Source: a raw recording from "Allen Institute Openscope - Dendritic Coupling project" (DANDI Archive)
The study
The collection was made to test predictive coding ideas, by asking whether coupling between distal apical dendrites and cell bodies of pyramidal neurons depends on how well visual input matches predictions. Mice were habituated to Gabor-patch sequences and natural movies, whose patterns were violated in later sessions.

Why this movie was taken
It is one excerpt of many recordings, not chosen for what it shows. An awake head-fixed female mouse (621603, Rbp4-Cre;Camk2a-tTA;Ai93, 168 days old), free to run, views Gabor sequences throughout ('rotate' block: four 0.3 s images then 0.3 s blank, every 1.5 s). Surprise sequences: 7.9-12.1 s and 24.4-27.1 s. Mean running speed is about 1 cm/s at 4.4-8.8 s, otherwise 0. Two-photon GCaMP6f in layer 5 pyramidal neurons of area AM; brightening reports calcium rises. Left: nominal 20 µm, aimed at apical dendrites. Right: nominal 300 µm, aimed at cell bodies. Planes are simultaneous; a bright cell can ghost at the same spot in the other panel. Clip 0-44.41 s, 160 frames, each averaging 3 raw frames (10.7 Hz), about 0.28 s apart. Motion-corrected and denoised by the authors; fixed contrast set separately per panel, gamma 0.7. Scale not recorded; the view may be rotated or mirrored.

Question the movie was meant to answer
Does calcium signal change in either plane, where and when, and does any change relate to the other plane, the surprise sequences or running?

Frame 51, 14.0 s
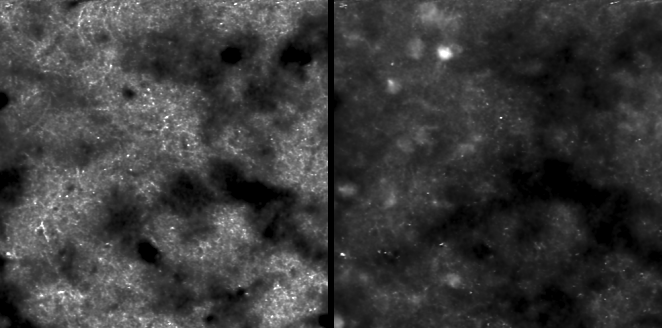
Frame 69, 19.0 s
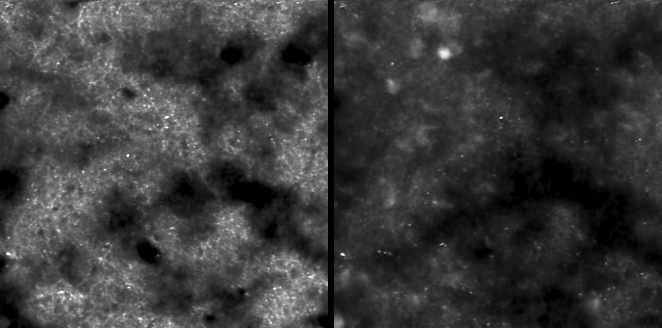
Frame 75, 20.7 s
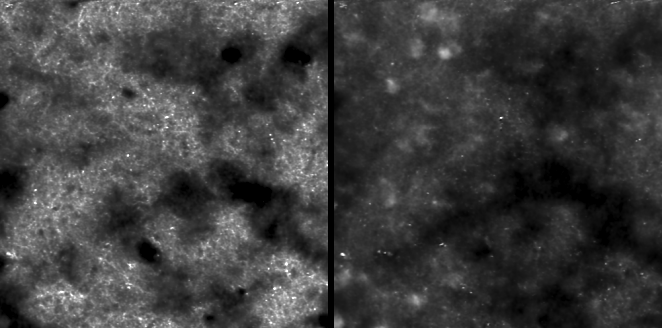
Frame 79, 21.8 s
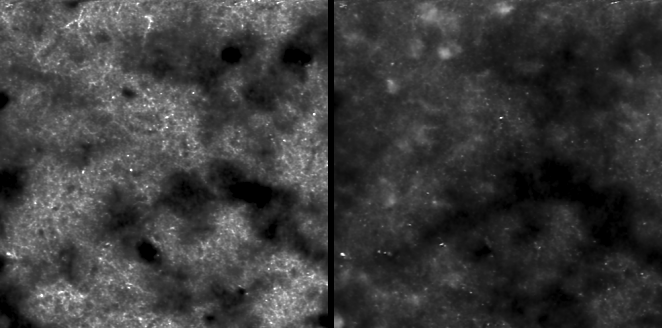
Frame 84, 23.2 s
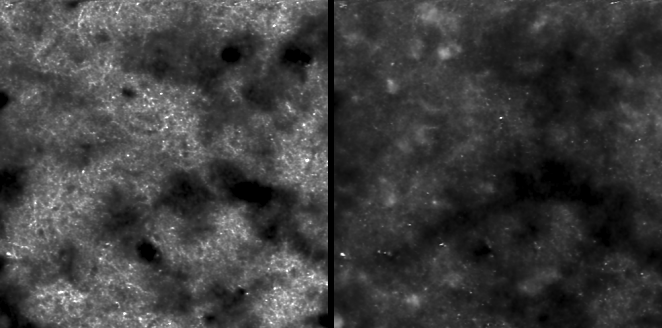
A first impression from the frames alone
How abruptly the soma's calcium rises, rather than how high it gets, seems to predict whether its candidate tuft lights. Seen in the movie: the flanking segments brighten with abrupt somatic jumps (16.2-16.5, 24.0-24.3, 35.2, 42.5-42.7 s). They stay dark when the soma climbs gradually (raised from about 12.6 s to saturation near 14 s; 28.8 to 30.4 s). The soma looked larger and brighter at 30.4 s than at 24.0 s, yet a segment lit only at 24.0 s, so peak somatic calcium alone does not explain it. Known: high-frequency bursts recruit dendritic calcium electrogenesis better than slow spiking. Inference: tuft entry may depend on instantaneous burst rate, and summed somatic calcium would hide that. There are only about six events, saturation hides true peaks, and the 24.0 s jump followed a slight creep.

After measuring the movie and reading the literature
Dendrite response not explained by somatic abruptness
In one mouse cortical neuron, nearby surface dendrite segments brightened in four of six calcium events of the cell body below, but the second-steepest event left them near background and the least steep lit one of them, so steepness alone does not explain which events reach the surface.

Layer 5 pyramidal cells send a dendrite to the surface, where it branches into a tuft. The first reader proposed that two shallow segments, seemingly the tuft of a bright deep soma, light when somatic calcium jumps and stay dark when it climbs.

The decisive test, unclipped full-rate traces over the session with burst rate measured, cannot be run here. What follows is six events of one cell.

The segments are real and follow the soma's rises in time better than any time shift of it, even without the large last event. Both exceed quiet-window noise in 3 of 6 events, at 16.2, 34.9-35.2 (upper only just) and 42.5-43.0 s; the lower one alone does so at 24.0 s. Ownership is inferred. On day 160 the matching upper spot lights in 2 of 2 events of the presumed same soma, but the lower structure also brightens when a neighbour fires.

The reader was right that peak alone fails: the soma was brighter at 30.4 s than at 24.0 s, yet the lower segment lit only at 24.0 s.

Absolute slope fails too, in 2 of 6 events. The soma core clips soon after 14.0 s, hiding its steepest part. At its edge, where few pixels clip, brightness jumps by 137 units in one frame, against 81 and 91 in the events at 16 and 35 s that lit both segments. Only the last event is steeper. Never-clipped pixels around the soma and around its ghost agree on second place. Yet the segments stayed within quiet range (at most a very weak response), while the ghost between them brightened. Conversely the edge ring's least steep event, 24 s, gave the second-largest lower response. Slope does correlate with the upper segment, but peak does as well or better.

A weaker form survives at about 15%. Both dark events followed a ramp. The 30 s event was truly slow. The 14 s event was slower than lit ones in two of three measures, clearly so in the ghost edge (0.66 s against at most 0.37 s), but tied with a lit one in the third. Frame timing alone spreads an abrupt rise over 0.17-0.34 s, and I chose the measure afterwards.

Averaging three frames, the authors' denoising, clipping and a 44 s excerpt could all have shaped apparent abruptness; clipping demonstrably did at 14 s. Bursting and any other cause are untested.

What is left is familiar. Francioni et al. (PMC6974354, opened) report about 40% of somatic transients undetected in the distal tuft, some relatively large, and ex vivo triggering by bursts or tuft depolarisation. No paper on this dandiset was found. Nothing new is established.

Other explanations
1. Absolute slope sets entry (reader's idea, simple form): fails at E1 and at E3-lower, 2 of 6 events. ~5%.
2. Normalised rise time or a preceding ramp (reader's idea, weaker form). For: E4 is truly slow (20-80% rise 1.18 s ring, 1.24 s lateral, 0.97 s ghost edge). E1 is slowest of the rest in the ring (0.41 s vs 0.34-0.38 s lit) and clearly slower in the ghost edge (0.66 s vs 0.25-0.37 s). Rank rho -0.77 / -0.83 (ring), -0.71 / -0.77 (lateral), -0.49 / -0.43 (ghost edge). Against: in the lateral ring E1 ties lit E5 (both 0.41 s); frame timing alone spreads the rise of one abrupt transient over 0.17-0.34 s (simulation); the metric was picked afterwards; a perfect 4-against-2 split arises by chance 1 in 15; E3-upper is dark despite a quick rise. ~15%.
3. Peak with a threshold: E1 and E4 outrank E3 in ring peak, yet E3-lower lit. It ranks the upper segment as well as slope does. ~5% as sole cause.
4. Ghosts of the deep plane: the soma ghost is a separate spot and brightens at E1 without the segments. At E6 the deep panel shows blobs of similar size below the soma, so some bleed in either direction cannot be excluded; at E3 the lower segment rises ~60 with only ~10 in the deep panel (read from a check plot). ~10%.
5. Another cell supplies one or both segments: in this movie no other detected soma correlates with them, but soma 103,204 also brightens at E6, day 160 shows lower-structure activity with a neighbour's event, and cells outside the plane are invisible. ~30%, mainly the lower segment.
6. Authors' denoising altered brief events: not testable without raw frames.

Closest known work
PMC6974354 (Francioni 2019; opened, passages read): awake mouse V1 L5, GCaMP6s, semi-simultaneous soma, trunk and tuft. Same: about 40% of somatic transients go undetected in the distal tuft, including some relatively large ones; ex vivo, coupled signals can be triggered by high-frequency bursts or strong tuft depolarisation. Differs: V1; analyses amplitude, distance and spike frequency; no test of somatic calcium slope in the passages read; branch-specific events about 3%, while here 1 of 4 lit events was lower-segment only (identity untraced). It cites Beaulieu-Laroche 2019 (not opened): 73.4% of somatic events paired with dendritic ones.
PMC10192216 (opened, passages read): somata and apical dendrites over days; different dataset, no such pairing seen.
PMC3693071 (abstract only): high-frequency spiking in awake rat prefrontal cortex and critical frequency for dendritic calcium spikes; same burst idea, no soma-tuft imaging mentioned.
PMC10860604 (abstract only): pattern violations in somata and distal dendrites.
PMC13050696 (abstract opening only): review of variable backpropagation into tufts.
Left as new: nothing established; only the untested rise-time version.

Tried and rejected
Soma core for peak and slope: rejected, clipped. Extrapolated soma peaks from rings: fit r 0.39-0.83 on unclipped frames, used for rank only; they agree that E1 is second in slope and highest or near-highest in acceleration, except in the ghost core, where E1 and E5 nearly tie (65, 63) and E6 accelerates most; that ghost core itself partly clips. Day-171 movie 15983756: left panel resembles the deep one (mean-image r 0.93), so not testable. Day-160 movie 15983660: my first reading of three events of this soma was wrong: the second is mainly a neighbour's (neighbour core +80, this soma's left edge +7 to +10). Automatic soma-segment search over main plus three others: 8 unverified pairs (2 main, 0, 2, 4), one main pair being another soma's ghost; 3-5 events each after leave-out; slope beat peak in 0 of 8, so no support, but power is very low. Gabor phase: E1, E5 and E6 start near the same phase (0.01-0.06 s), one dark and two lit, so it does not separate them. Running is zero at all six events and none falls in a surprise window (supplied metadata). Rec_15984322 was not opened.

